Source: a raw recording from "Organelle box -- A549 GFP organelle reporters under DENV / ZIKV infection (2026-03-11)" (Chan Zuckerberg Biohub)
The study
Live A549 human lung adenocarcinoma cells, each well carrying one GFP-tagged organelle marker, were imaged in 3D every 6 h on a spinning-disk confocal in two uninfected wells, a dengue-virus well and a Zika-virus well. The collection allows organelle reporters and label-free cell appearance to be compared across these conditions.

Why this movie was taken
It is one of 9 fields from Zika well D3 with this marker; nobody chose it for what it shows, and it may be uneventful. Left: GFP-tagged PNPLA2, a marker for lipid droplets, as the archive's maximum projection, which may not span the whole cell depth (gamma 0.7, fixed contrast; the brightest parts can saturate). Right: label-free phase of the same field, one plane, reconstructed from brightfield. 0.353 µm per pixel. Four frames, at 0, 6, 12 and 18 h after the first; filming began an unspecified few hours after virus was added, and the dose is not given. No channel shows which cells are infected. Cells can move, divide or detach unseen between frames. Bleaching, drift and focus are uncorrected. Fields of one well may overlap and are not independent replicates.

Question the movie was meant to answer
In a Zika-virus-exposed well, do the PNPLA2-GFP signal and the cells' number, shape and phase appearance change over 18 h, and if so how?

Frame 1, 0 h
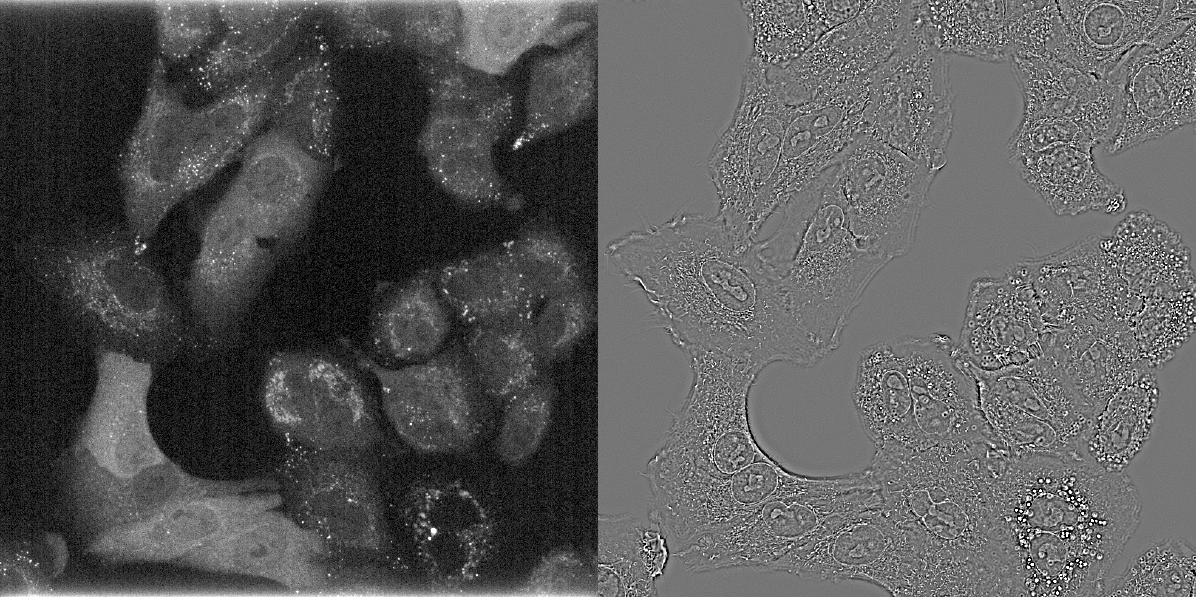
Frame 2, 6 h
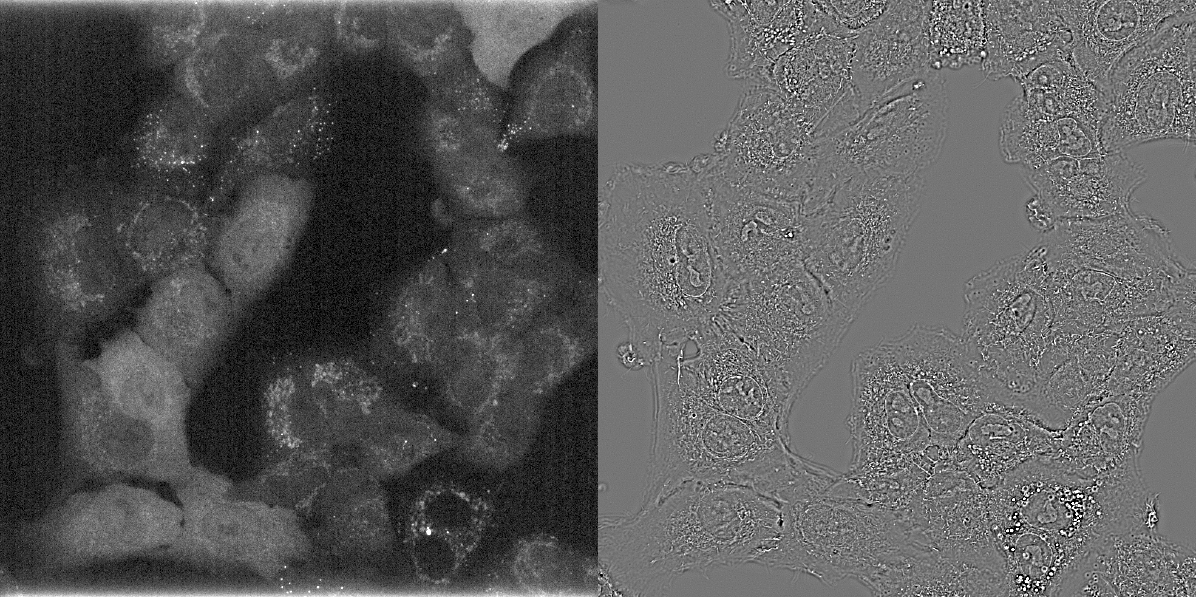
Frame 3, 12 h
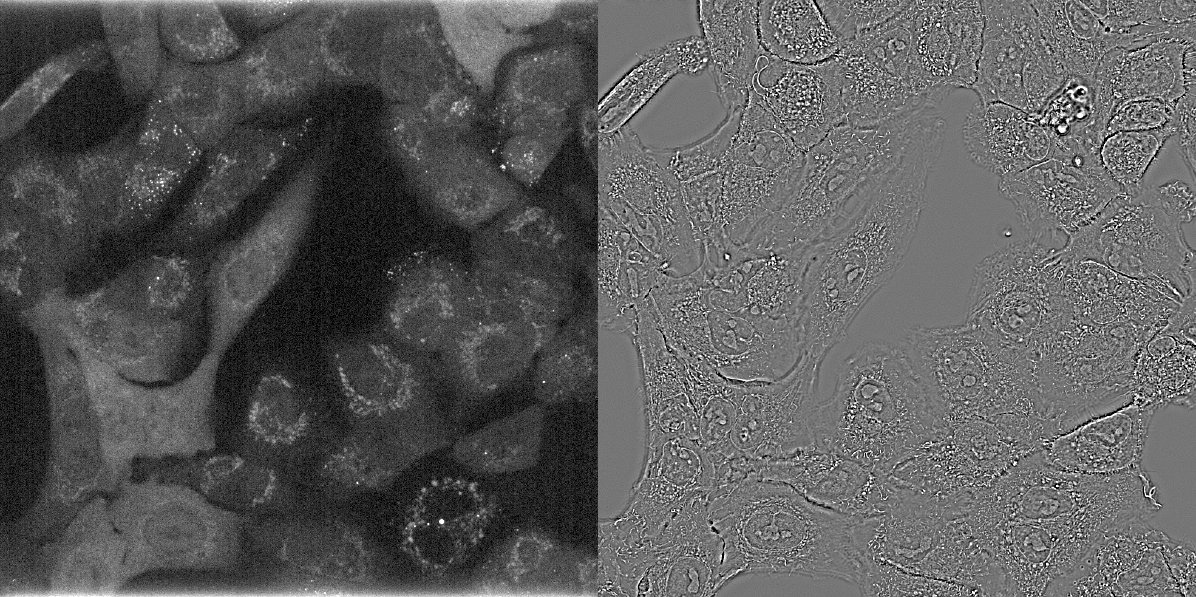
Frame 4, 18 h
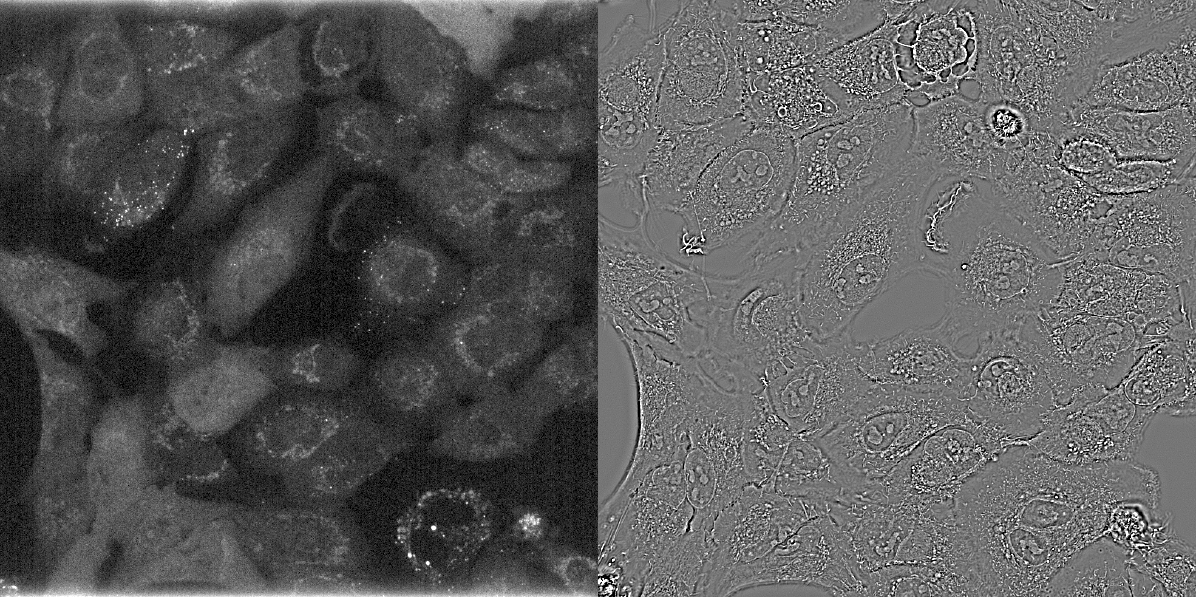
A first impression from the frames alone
A binucleate cell stays almost in place for 18 h and keeps its puncta while its large refractile bodies disappear: possible senescent or polyploid cell with lysosomal residual bodies. Seen: the ring of puncta keeps nearly the same position and spacing around two dark nuclei in all four frames, while neighbouring cells migrate, change shape and exchange contacts. Its diffuse reporter is near background. The large refractile bodies, obvious at 0 and 6 h, are missing from phase by 12 h, although its nuclei are sharp. Known: senescent or polyploid A549 cells can be large, weakly motile, multinucleate and rich in autofluorescent lipofuscin. Inference: the puncta may be long-lived lysosomal material rather than PNPLA2, and the refractile bodies a separate, fast-turning pool of vacuoles or droplets that is emptied, fused or exocytosed within 12 h. The earlier notes cover the mismatch between puncta and bodies; the immobility and the senescence reading are additional.

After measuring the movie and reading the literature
Two-nucleus cell loses bright granules within 12 hours
In one of one cell followed in a Zika-exposed well, an apparently two-nucleus cell with very little green reporter lost most of its large refractile granules over 12 hours while the number of its glowing dots did not fall, but a cell in an uninfected well lost granules too, and nothing tests whether either is due to virus or to senescence.

What is missing comes first. No stain, second wavelength, membrane or infection marker, or phase z-stack is available, so senescence, ploidy, autofluorescence, lysosomal identity and viral cause are all untested. The case is one cell in four frames.

The central change is real. The cell at lower right begins with dozens of large refractile bodies around two nuclear outlines. Counts fall 75, 49, 17, 18, or 40, 31, 4, 3 with a stricter threshold. Its puncta number 73, 78, 82, 82. Phase shows one plane, so bodies could have left it; nuclear outlines nevertheless match their GFP shadows in all four frames (by eye).

Two parts of the first note do not stand. The puncta are kept as a ring and a number, not as an identifiable pattern: 30-38% match between frames, hardly different from rotated patterns. Stillness is not shown to be unusual: the nuclear pair moves about 4 µm net and 10 µm along its path (derived), and two other cells also stay near their places by eye, though neighbours were not measured.

Bodies and puncta do behave differently in this cell. The bodies show no excess GFP in 12 of 12 settings at 0 and 6 h, while the small grains at 12 and 18 h coincide with GFP in 8 of 8 testable settings. But unlabelled granules are common in this line: 35 of 55 granule-rich clusters across six movies give z below 2. The mismatch therefore does not mark a special compartment.

Controls make the loss ordinary. A reporter-poor cell in an uninfected well falls from 62 to 16 and 20 bodies, though the frame edge cuts it and it lacks bright puncta. Granules also fall from 67 to 8 in a region of the main field between 0 and 6 h, through which cells move. No other movie opened shows the full combination (0 of 5).

I favour, at about 55%, ordinary turnover or dispersal of droplet-like bodies in a probably binucleate, reporter-poor cell, beside a punctate signal of unknown identity: autofluorescent material or weak PNPLA2-GFP on small droplets. A focus or thickness change remains at 25%, senescence at 7%, Zika at 7%. The nearest opened paper reports droplet loss after Zika in Huh7 (PMC9667116); polyploid A549 cells (PMC6199859) and droplets in senescent microglia (PMC12727127) are known separately. What is left as new is a description of one cell. The z-stack, a second excitation wavelength, and lipid and LAMP1 stains would decide it.

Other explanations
1. Senescent or polyploid cell with lipofuscin (first reader): about 7%. For: apparently two nuclei, flat, puncta ring persists with low diffuse reporter. Against: ordinary-sized nuclei; immobility not shown to be unusual; individual puncta not shown to persist. No senescence test possible. Autofluorescent puncta without senescence: about 45%, untested.

2. Focus or cell-thickness change hides the bodies: about 25%. For: one phase plane; cells spread; granules also fade elsewhere between 0 and 6 h. Against: outlines match GFP shadows at four of four times (by eye); field phase texture 24.9/23.3/29.9/31.9 does not fall by 12 h, though dying cells add to it.

3. Zika-driven lipid-droplet loss: about 7%. For: published in Huh7 (PMC9667116). Against: similar fall in one uninfected cell; infection status unknown. One cell per condition cannot exclude a contribution.

4. Puncta are weak PNPLA2-GFP on small droplets: about 35%, compatible with the main account. For: 12 and 18 h phase grains coincide with GFP. Against: large bodies unlabelled; diffuse reporter near background.

5. Two closely apposed cells: about 10%; no membrane marker.

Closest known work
NEAREST: PMC9667116 (opened): ZIKV lowers lipid-droplet number, size and triglyceride in Huh7 at 24 h through lipophagy. Same: fewer droplets in a Zika setting. Differs: fixed, stained populations of hepatoma cells; here one live A549 cell with bodies of unproved identity, and an uninfected cell does likewise. Left as new: only a single-cell description of bodies lost while a puncta ring is kept.

PMC12727127 (passages): label-free holotomography of droplets in H2O2-induced senescent microglia; droplets less mobile, accumulation cited as a senescence marker. Here droplet-like bodies are lost.

PMC6199859 (passages): staurosporine-induced polyploid giant A549 cells, at least threefold larger in diameter, polynucleated cells in treated but not untreated cultures. Same line; no drug and ordinary-sized nuclei here.

PMC6922317 (passages): label-free droplet number and dry mass over hours in HeLa; loading with oleic acid, not loss.

PMC11166935 (abstract only): label-free droplet perturbation in SARS-CoV-2 infection. PMC11721518 (abstract only): starvation-driven, ATGL/PNPLA2-mediated droplet lipolysis.

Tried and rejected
- Persistence of individual puncta: not above rotated nulls.
- Template matching for exceptional stillness: not exceptional; its displacements were unreliable and are not used. Neighbour speeds were not measured numerically.
- GFP mismatch as a distinctive feature: rejected, 35 of 55 clusters give z<2.
- Automatic search for body-rich cells: many hits are rounded, vacuolated or dying cells, so it gives no prevalence.
- Field-wide blob counts as focus control: 35/9/56/100 bright blobs outside the cell, confounded by dying cells.
- First-draft inference that bodies are dense because bright-cored: kept only as a hint; cores turn to rings at 6 h.
- Literature searches for A549 lipofuscin or autofluorescence gave no match.

